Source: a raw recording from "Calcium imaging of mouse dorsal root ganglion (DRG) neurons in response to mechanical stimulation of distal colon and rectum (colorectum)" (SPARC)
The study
The authors image DRG sensory neurons in an ex vivo preparation still connected to the colorectum, and apply mechanical stimuli (distension, mucosal shear) and then chemical ones, to characterise colorectal afferents and locate them in thoracolumbar and lumbosacral ganglia.

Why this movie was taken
It is one of many recordings, each covering one ganglion and one stimulus. Here it is the S1 ganglion of a female mouse, 20.1 weeks, zymosan group. The stimulus, read from the file name, is fluid flow along the colorectal lining; onset times are not recorded. VGLUT2 sensory neurons express GCaMP6f (brighter when calcium rises); only a small share of a ganglion's neurons serve the colon. Widefield, 175 frames over about 35 s (timed from this mouse's other recordings), one frame in 12 kept, so brief events can be missed. Scale not recorded. Top: fluorescence as deposited, reduced in size. Bottom: same field, aligned, each spot's rise over its baseline relative to its surroundings (black none, white 4%), lightly smoothed. It hides field-wide changes; focus shifts, movement or debris can light it up, and rings or crescents are probably dust. The recording was not chosen for its content and may be uneventful.

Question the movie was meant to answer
Do any neurons in this ganglion change their calcium signal during mucosal shear, and if so which, when and where?

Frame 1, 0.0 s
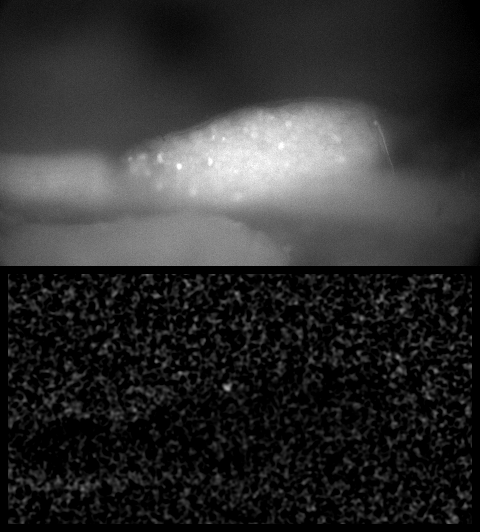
The S1 dorsal root ganglion holds the cell bodies of sensory neurons whose peripheral axons run to targets including the colorectum and whose central axons enter the sacral spinal cord. When fluid shears the mucosa, mechanosensitive endings of colonic afferents can depolarise. If they fire, spikes reach the soma, open voltage-gated calcium channels and brighten GCaMP6f within a fraction of a second, with slower decay. The experiment asks which few somata do this; prior zymosan, used in other work to sensitise colorectal afferents, might make such responses easier to evoke.

The ganglion is seen here as a bright swelling continuous with dimmer, probably nerve or root, tissue on both sides. Most somata blend into a diffuse glow, partly out-of-focus light, while a scattering stand out, especially toward its tapered end. Steady brightness alone does not show firing: these cells may express more indicator, hold higher resting calcium or lie closer to focus.

Against its own baseline, nearly the whole ganglion is quiet. One compact spot on its upper margin is raised by a few percent, possibly a neuron already active or recovering from earlier activity, though slight movement of that edge could produce the same signal. With flow onset unknown, it cannot yet be tied to shear.

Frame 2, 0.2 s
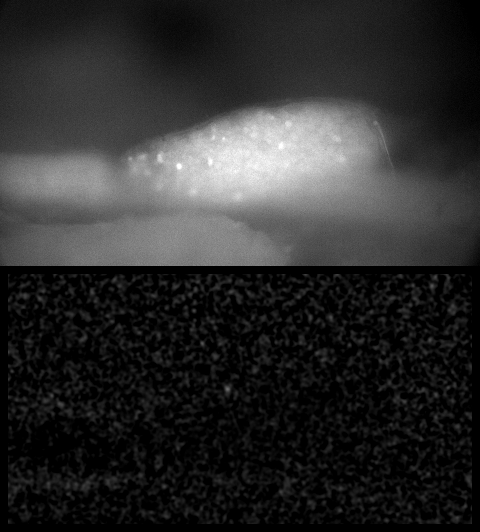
The ganglion remains essentially silent over this fifth of a second: no soma switches on, and the cells that stand out in the raw fluorescence keep the same pattern. If flow is already shearing the mucosa, it has not yet evoked a detectable calcium rise in any new neuron.

The one candidate, at the ganglion's upper margin, stays in place but falls to roughly half its earlier elevation. Its persistence in two successive frames makes random noise less likely. A neuron whose spiking had just stopped could look like this, as pumps and exchangers clear calcium and GCaMP6f releases it. However, the background flicker also drops across the whole field, so part of the fall may not be cellular, and a small shift of the ganglion's edge remains possible. Two frames cannot separate a decaying transient from these alternatives; a later rise in the same spot, with a sharp onset and slower decay, would favour a neuron.

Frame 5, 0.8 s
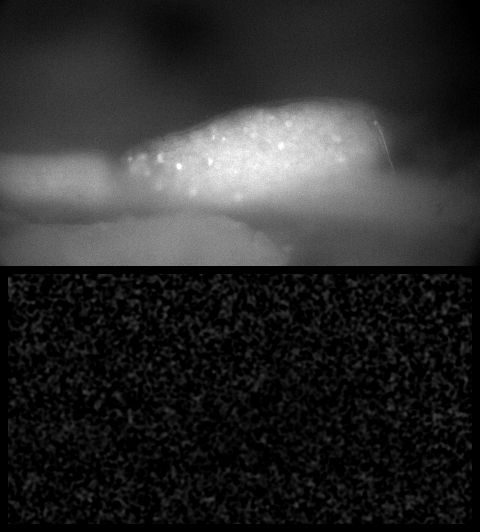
The ganglion is at rest: no neuron shows a new calcium rise over these 0.6 s, and the cells that stand out in raw fluorescence do so as before. If fluid is already shearing the mucosa, it is not driving detectable spiking in the somata in view. Colonic afferents are few here, so silence across the rest of the population is expected anyway.

The candidate at the upper margin has sunk into the background, almost gone by 0.4 s and undetectable from 0.6 s. GCaMP6f could report a small, brief calcium transient clearing this quickly, although larger somatic transients last longer. Faint bands along the edges of the neighbouring nerve or root fade over the same period, so that tissue was probably settling as recording began. The ganglion's own margin on either side of the candidate does not light up with it, however, so a neuron remains a better reading than edge movement. The quiet state now provides a baseline for judging any shear response.

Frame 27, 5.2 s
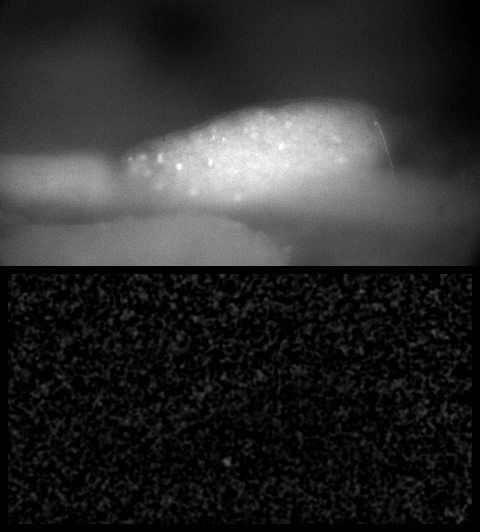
A neuron near the ganglion's lower margin makes a first, small calcium rise just as the ganglion itself is displaced. Its site is flat until 4.8 s; at 5.0 s a compact, soma-sized patch stands about 1% above its baseline, close to but not on a soma visible in raw fluorescence, and it is still there at 5.2 s. A dim or slightly deeper cell could look like this: spikes arriving from its peripheral axon would open calcium channels in the soma, and overlying glow would dilute GCaMP6f's fractional rise.

At the same moment the ganglion steps aside by about a thousandth of its length, after holding still for over four seconds. Flow beginning to load the colorectum and tug on the attached nerve is a likely cause, which would put this rise near stimulus onset. Movement alone could also light a spot, so growth or repetition in the same place is still needed.

The upper-margin candidate is not silent. It flashes by about 2.5 to 3% in raw fluorescence at roughly 1.0, 2.2, 3.4, 4.0 and 4.6 s, before the ganglion moves, and varies two to three times as much as neighbouring points on that edge. A neuron firing occasional spikes without any stimulus is now the better reading.

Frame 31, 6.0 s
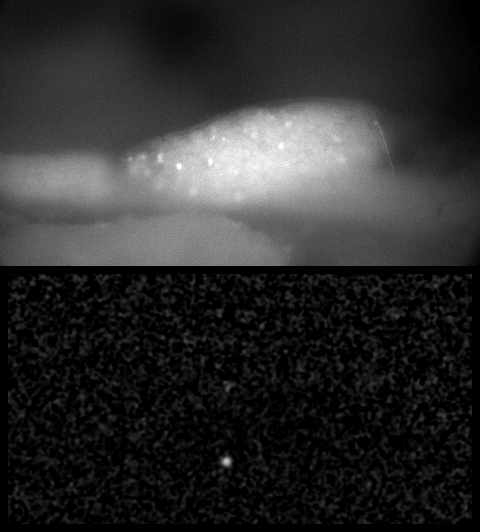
One neuron near the ganglion's lower margin now probably fires. Its soma-sized spot falls back almost into the flicker by 5.6 s, is barely visible at 5.8 s, then jumps to roughly 3% above its own baseline by 6.0 s. The ganglion stays in its displaced position while the first rise fades, so the fade fits calcium being cleared rather than movement. That first rise may have been one or a few spikes. A burst probably followed, with closely spaced spikes letting in calcium faster than pumps could remove it.

The return to the same place, the compact round shape and the quiet surroundings make a soma very likely. The true fractional rise is probably larger, because out-of-focus glow dilutes it.

Two weaker sites also change. A small spot a little inside the lower margin, toward the blunt end, rises by about 2% in raw fluorescence at 5.6 s and is fading by 5.8 s, as a neuron firing one or a few spikes would. The upper-margin candidate flashes again at 5.8 to 6.0 s. The rest of the population stays silent, as a sparse afferent response would predict. If the displacement at 5.0 s marks the start of flow, these first events follow it within about a second.

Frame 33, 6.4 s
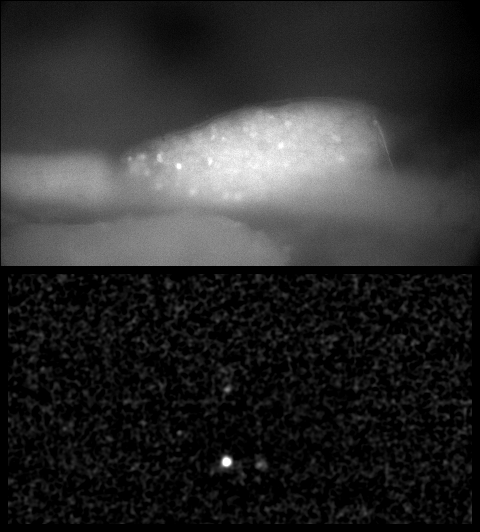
The neuron at the lower margin is now strongly active, making a single burst or continued spiking more likely than a stray spike. Its soma reaches the 4% display limit by 6.2 s and is still there at 6.4 s; in raw fluorescence it stands about 10% above its surroundings. It has also emerged there beside an already visible soma, which supports the earlier idea of a cell too dim at rest to see.

A second neuron probably begins to respond nearby, toward the blunt end. Its patch appears at 6.2 s and strengthens by 6.4 s, but is weaker and broader, as a deeper soma blurred by tissue might be. The upper-margin candidate has also become compact and lasted for several frames, so a neuron there is more plausible than edge movement.

The ganglion begins to be jolted back and forth between 6.0 and 6.4 s, by far more than its earlier drift. Pulsing flow through the colorectum, pulling on the attached nerve, would do this, so the near-simultaneous onsets now point toward shear as a shared drive, though the movement is only an indirect sign of flow. The jolts are too small to create the bright soma, since its resting neighbour does not change with it. A faint point beside the brightest soma could be slight movement.

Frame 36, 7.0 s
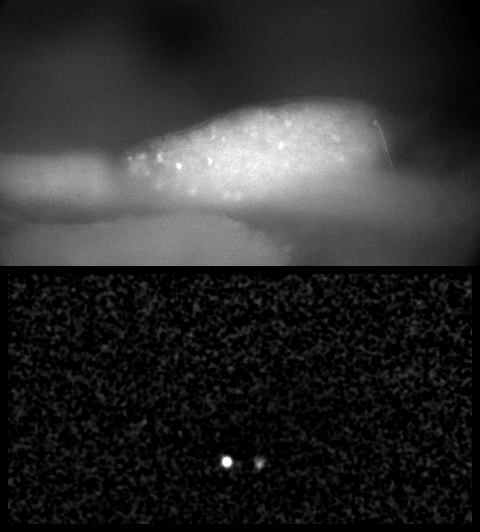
The two neurons near the lower margin are now in sustained activity, while most of the ganglion stays quiet and goes on being jolted. The first holds at the 4% display limit throughout these 0.6 s, and in raw fluorescence it still creeps up, from about 10 to 12% above its surroundings. A single early burst would already be clearing, so GCaMP6f is probably reporting continued spiking.

The second, toward the blunt end, keeps climbing, reaching roughly 2% and becoming more distinct by 7.0 s. Its persistence in one place makes a real neuron likely. The slow rise suggests spikes adding calcium step by step rather than one short burst. The irregular outline could be a deeper soma blurred by tissue, or two overlapping cells.

The upper-margin candidate fades after 6.6 s and is lost in the flicker by 6.8 s. This flash is longer than its earlier ones, but its brevity still fits only a few spikes. The sustained response thus rests on two neighbouring cells, both switched on within about half a second of the first jolts.

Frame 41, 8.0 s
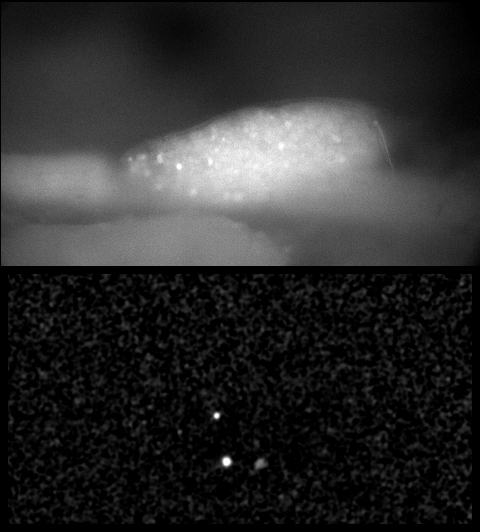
A third neuron joins in, well inside the ganglion and away from both its margins. Its soma is only a hint at 7.4 s, grows with each frame and approaches the 4% limit by 8.0 s. This stepwise climb at a fixed place, while the whole ganglion shifts slightly, favours spikes adding calcium faster than the cell clears it over movement. Its compact, sharp outline suggests a small soma near focus.

The first neuron stays at the display limit, but raw fluorescence shows it peaking near 14% above its surroundings at 7.4 s and falling to about 9% by 8.0 s, so calcium clearance now outpaces entry. The second has passed its peak and holds at about 1.5 to 2%, broad and irregular.

The small spot just inside the lower margin, last seen at 5.6 s, jumps up again by nearly 3% in raw fluorescence at 7.4 s and fades over the next half second. A repeat at the same place makes a fourth active neuron probable.

The third starts over a second after the first two, too long for axonal conduction over a few centimetres. If shear drives all three, their endings may differ in threshold or meet the flow at different times. A faint, steady signal on the brightest resting soma could be slight misalignment.

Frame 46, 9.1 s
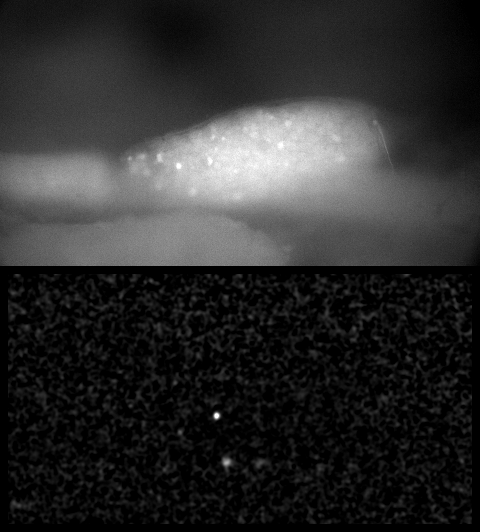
The first two neurons are now recovering, while the third stays active. The first leaves the 4% limit around 8.6 s and falls smoothly to roughly 2.5% by 9.1 s, and its soma sinks back into the glow in raw fluorescence. Spiking has probably slowed or stopped, letting pumps and exchangers clear calcium faster than it enters. The second fades to under 1% over the same period.

These two neighbours rose and now fall almost together, which fits endings that adapt to a shared drive. The ganglion is still being jolted as before, so if the jolts come from flow, the drive itself has not ended. Local defocus could contribute, but the resting soma beside the first stays visible. The third holds at the limit, so it adapts more slowly or fires independently.

The probable fourth neuron, between the second and the ganglion's interior, fires again: its spot is faint at 8.2 s, jumps to nearly 3% in raw fluorescence at 8.4 to 8.6 s and has almost gone by 9.1 s. It lies clearly apart from the second neuron, its sudden rises keep returning to one place, and they do not follow the ganglion's displacement, so one or a few spikes explain them better than movement.

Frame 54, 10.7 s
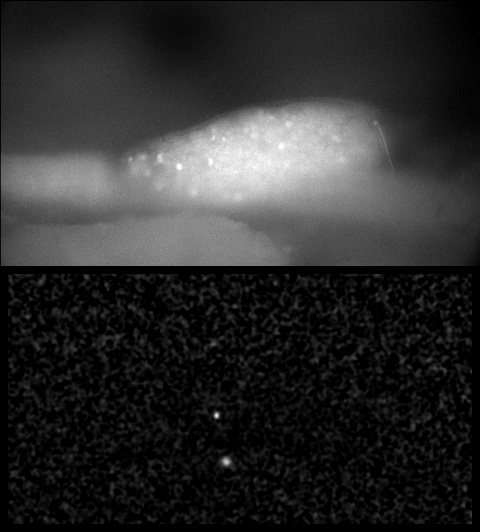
The first neuron finishes recovering, then fires a second time, while the third dims. The first neuron's soma fades almost into the flicker by 10.1 s, so its GCaMP6f signal needed about 1.5 s to fall from the display limit, as expected when pumps and exchangers clear calcium after spiking stops; other work on these ganglia also finds return to baseline within 1 to 2 s (PMC6513768). It is up again at 10.5 s and reaches roughly 3% by 10.7 s, probably because a new burst reopens calcium channels. A repeated fast rise and slower fall at one fixed place is strong evidence for a real neuron.

The third holds at the limit until about 10.3 s, then drops by roughly a third by 10.7 s as the first brightens, so a focus change affecting both is unlikely. Its spiking has slowed, though it may not have stopped. The second neuron is lost by about 9.5 s and has not rejoined, which weakens my earlier idea that it and the first follow one drive throughout. The ganglion is still being jolted, so fluctuating shear could re-excite one sensitive ending, but a spontaneous burst is not excluded.

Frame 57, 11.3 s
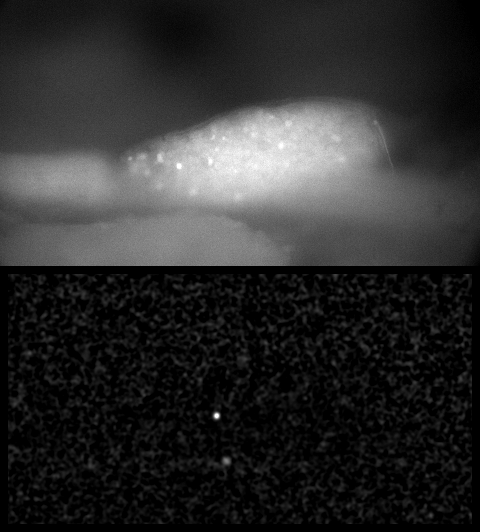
The third neuron returns to high activity while the first recovers from its brief second burst. The third's soma, inside the ganglion, bottoms out at about 60% of its plateau at 10.9 s, then is back near the 4% display limit at 11.1 and 11.3 s. Spiking probably slowed and then resumed before pumps could clear most of the calcium.

The first neuron peaks near 3% around 10.9 s and falls to about 2% by 11.3 s. This second rise is smaller and briefer than its first, suggesting fewer spikes, perhaps because its ending has adapted or its drive is weaker. The second neuron and the rest of the ganglion stay silent. The two active cells thus follow separate, briefly opposite time courses, as different receptive fields under an uneven flow, or independent spontaneous firing, would produce.

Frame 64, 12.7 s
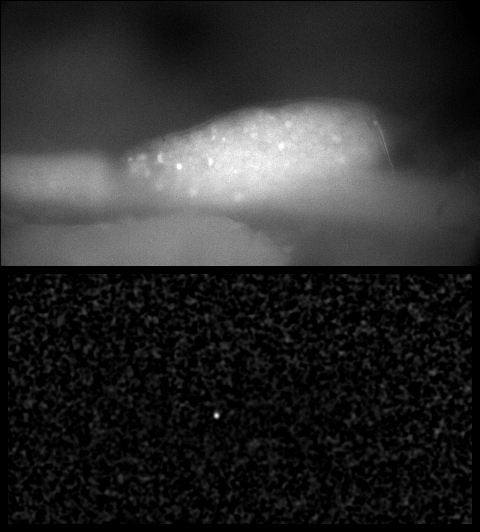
The first neuron has recovered from its second burst, and the third is starting to dim again. In the first, GCaMP6f falls from about 2% at 11.3 s to barely above the flicker by 11.7 s, with no more than a trace at 12.1 s. This decay takes roughly a second from its peak, similar to the first recovery, so pumps and exchangers probably cleared the calcium with little further spiking.

The third stays near the display limit until about 12.5 s. By 12.7 s its saturated core has narrowed, which fits slowing spikes, but an earlier dip reversed, so I would not call this recovery yet.

The probable fourth neuron fires once more. Its spot, separate from the silent second neuron, jumps by about 2.5% in raw fluorescence at 12.1 s and has nearly faded by 12.7 s. The abrupt rise and quick decay match its earlier events, as one or a few spikes each time would produce. Activity remains sparse and uncoordinated among the cells while the ganglion goes on being jolted.

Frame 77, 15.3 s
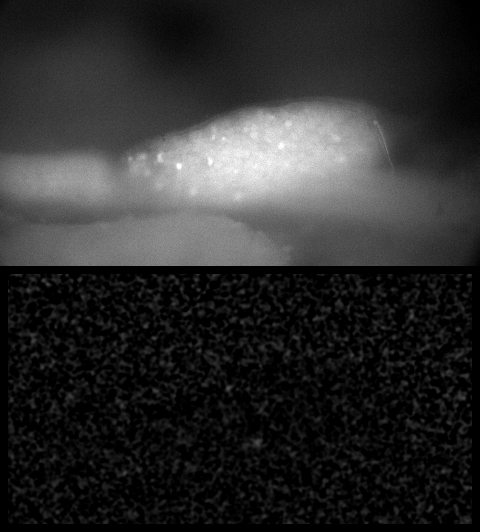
The third neuron recovers, and for about a second the ganglion is nearly quiet. The cell's GCaMP6f signal falls to under half its plateau by 13.1 s, is barely above the flicker at 13.5 s and is gone by 14.1 s. The narrowing at 12.7 s was thus the start of recovery: spiking probably stopped, and pumps and exchangers cleared the calcium within about a second, much as in the first neuron. Its high calcium for some five seconds before that therefore probably needed continued firing, since one early burst would have cleared sooner. The second neuron makes one faint rise, just under 1%, at 12.9 to 13.3 s.

The ganglion is still jolted about as strongly as before, so flow has probably not stopped. The silence from 14.1 s then fits endings that have adapted, or a pause in bursting, better than shear ending.

At 15.1 to 15.3 s the probable fourth neuron fires again, rising by about 2% in raw fluorescence at its usual place, three seconds after its last event. The upper-margin candidate also begins to flash again, clearly by 15.3 s.

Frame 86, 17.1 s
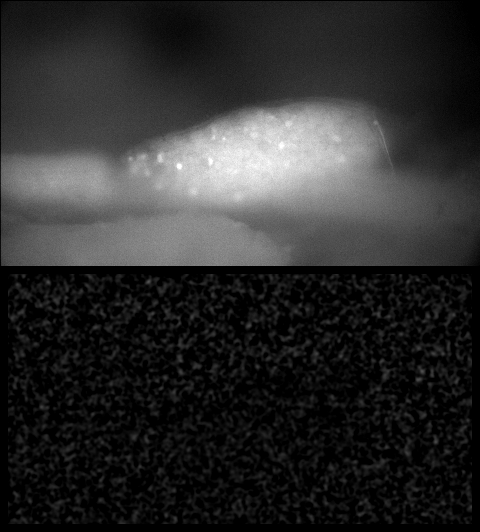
The ganglion goes back to near rest, and its two strongest neurons stay silent through 17.1 s. The probable fourth neuron has faded into the flicker by 15.5 s, so its calcium clears within about half a second, as expected after one or a few spikes.

The upper-margin candidate keeps flashing, by 2 to 2.5% in raw fluorescence at about 15.9 and 16.7 s, with the signal gone in between. It is compact and, unlike neighbouring points on that edge, its flashes do not follow the ganglion's displacement. A neuron firing isolated spikes explains this better than movement.

The first and third neurons show no detectable calcium elevation. The jolting continues, so if it comes from flow, their silence means adapted endings, a change in where the flow presses, or a pause between bursts rather than the end of the stimulus.

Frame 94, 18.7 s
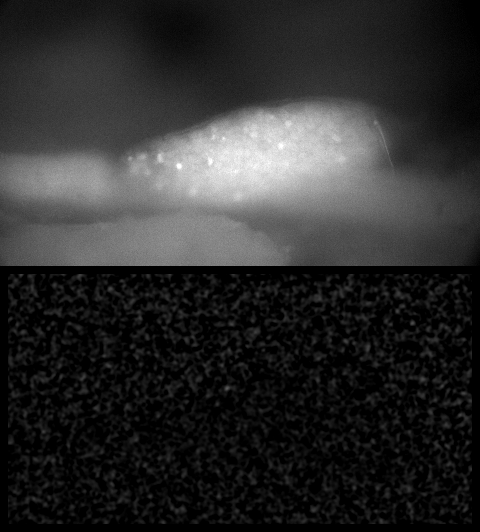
The first, second and third neurons stay at rest: none shows a convincing calcium rise over these 1.6 s, and the somata visible in raw fluorescence look the same. The third neuron has now been at baseline for over four seconds and the first for more than six, far longer than the first's brief pause between its two bursts. Yet the ganglion is still being jolted, so the flow has probably not ended. Adapted endings, a shift in where the flow presses, or a chance gap in bursting all remain possible.

The upper-margin candidate is the exception. It flashes by roughly 2 to 3% in raw fluorescence at about 17.3, 18.1 and 18.7 s, fading between, at the same small spot as before. A neuron firing single spikes or pairs at a low rate would look like this, and nothing ties its firing to the strong activity of the other cells.

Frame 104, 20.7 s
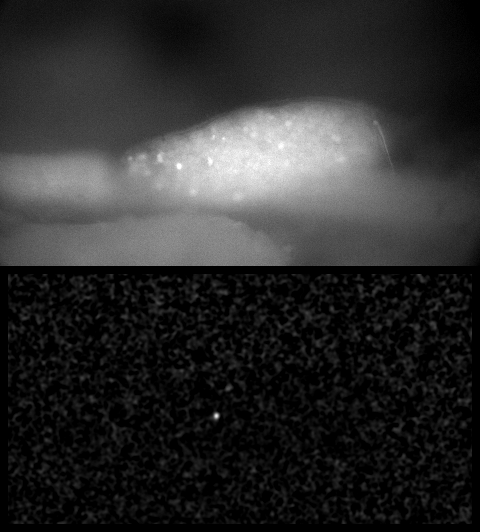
A neuron inside the ganglion fires strongly again, ending the quiet period. It is the third neuron, in the same place and equally small and sharp. Its soma is indistinguishable from the flicker at 19.7 s, a hint at 20.1 s, clearer at 20.3 s, and approaches the 4% limit by 20.7 s. That stepwise climb over about 0.6 s repeats its first onset, as if successive spikes let in calcium faster than pumps remove it. After some six seconds at baseline, the cell can evidently still be driven strongly, so lasting adaptation is unlikely. The ganglion has been jolted throughout the gap, so this is probably renewed firing within continuing flow.

The first and second neurons do not join in. The probable fourth makes another brief rise, about 2% in raw fluorescence at 18.9 to 19.1 s, a second before the third starts, so it follows its own timing.

The upper-margin candidate goes on flashing at about 19.3, 20.1 and 20.5 s. It began this run well before the third neuron's onset, which speaks against the two sharing one trigger.

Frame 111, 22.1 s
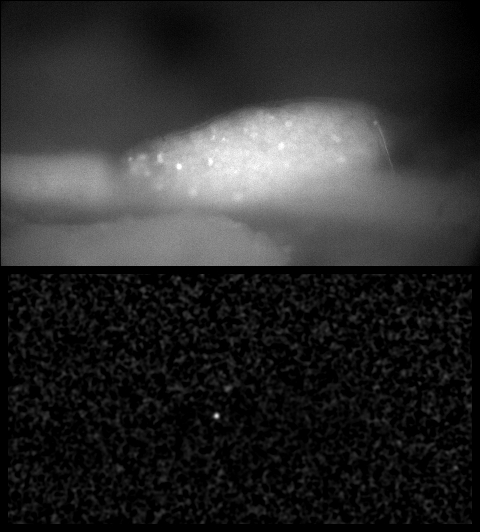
The third neuron goes on firing, most likely, through this 1.4 s, while the first and second stay silent. Its GCaMP6f signal stops climbing after 20.7 s and holds below the level of its first plateau, dipping by about a third around 21.7 to 21.9 s before it picks up again. Earlier, this cell lost its signal within about a second once spiking probably stopped, so a plateau of this length suggests that new spikes are admitting calcium about as fast as pumps and exchangers remove it, at a somewhat uneven rate. Flow that is maintained, as the continuing jolts of the ganglion suggest, and acts on a slowly adapting ending would do this, though a prolonged spontaneous burst is not excluded.

The upper-margin candidate flashes again near 21.3 and 22.1 s, by 2 to 3% in raw fluorescence. It is compact and returns to the same place, with no streak along the margin, which favours a weakly active neuron over edge movement. The rest of the ganglion is quiet.

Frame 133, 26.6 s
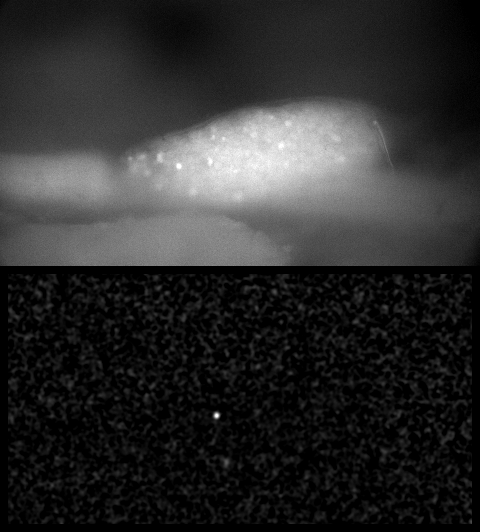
The third neuron's activity strengthens rather than fades, so this cell stays strongly active throughout. Its GCaMP6f signal rises from somewhat below the 4% limit at 22.1 s to the limit by 22.9 s and holds there to about 24.7 s, dips briefly at 24.9 s, then stays a little lower through 26.6 s. This second episode now exceeds six seconds. Because the cell earlier cleared its calcium within about a second, repeated spikes are probably still replenishing it. Sustained firing while the ganglion is still jolted fits a slowly adapting ending under continuing flow.

At 26.6 s a faint patch of about 1% appears at the first neuron's place near the lower margin. It could be that cell firing a few spikes, but one weak frame does not establish it. The probable fourth neuron fires briefly at 22.9 to 23.3 s, four seconds after its last event. The upper-margin candidate flashes repeatedly, at intervals mostly of 0.6 to 0.8 s until about 26.1 s, as a neuron firing at a low, fairly steady rate would. No further neuron joins, so recruitment in this ganglion stays narrow.

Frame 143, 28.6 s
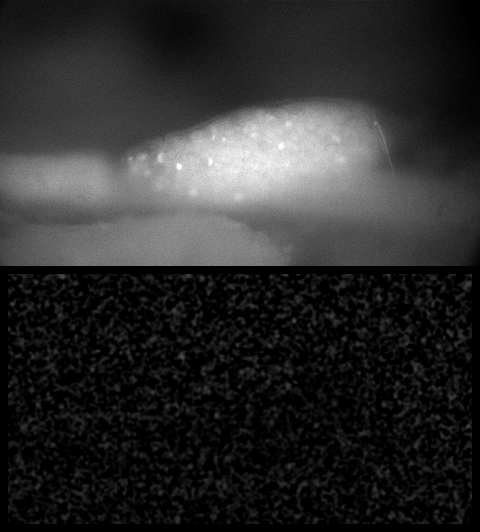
The first neuron fires a brief third burst just as the third neuron's long episode ends, and then the ganglion falls quiet. The faint patch near the lower margin at 26.6 s was a real onset at that cell's place: it is stronger at 27.0 s, peaks at roughly 2 to 2.5% at 27.4 s, and is almost gone by 28.2 s. Such a short rise and fall suggests a few spikes whose calcium is promptly cleared.

The third neuron stays bright to about 27.2 s, then declines steadily to a trace by 28.2 to 28.6 s. This repeats its earlier recovery of about a second, supporting the idea that continued spiking had sustained the plateau.

The jolting of the ganglion dies away over the same two seconds and has stopped by about 28.2 s, when the ganglion settles back near where it lay just before the jolting began. Flow that is ending would explain both the stillness and the shared decline, so shear now looks like the likely drive of these two cells. Defocus is unlikely because the resting somata stay visible. The upper-margin candidate gives a last flash of this run at 27.0 to 27.2 s.

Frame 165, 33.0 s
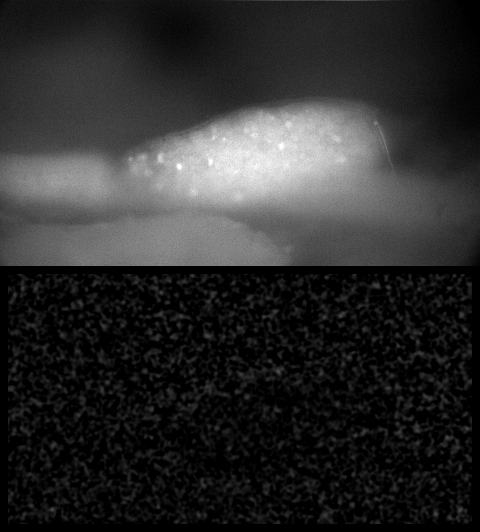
The ganglion is at rest and lies still, and its strongly active neurons show no convincing calcium rise between 28.6 and 33.0 s. The third neuron loses its last trace and the first stays at baseline, so GCaMP6f gives no sign of renewed bursts, while the somata visible in raw fluorescence remain in focus. Very brief firing could fall between the frames seen or stay below detection.

The silence begins as the jolting stops, which is what shear-driven afferents would do when flow ends. The third neuron earlier fell silent for about six seconds and then fired strongly again, so these four seconds alone cannot show that its drive has ended; the stillness of the ganglion is the stronger sign.

Diffuse signal along the upper margin comes and goes barely above the flicker, probably from slow drift of the edge. Within it, the small upper-margin spot flashes compactly by about 3% at 30.2 to 30.4 s and again near 31.0 s. It does so with the ganglion still, as it did before the jolting began, so this is probably a neuron with ongoing activity that does not need flow.

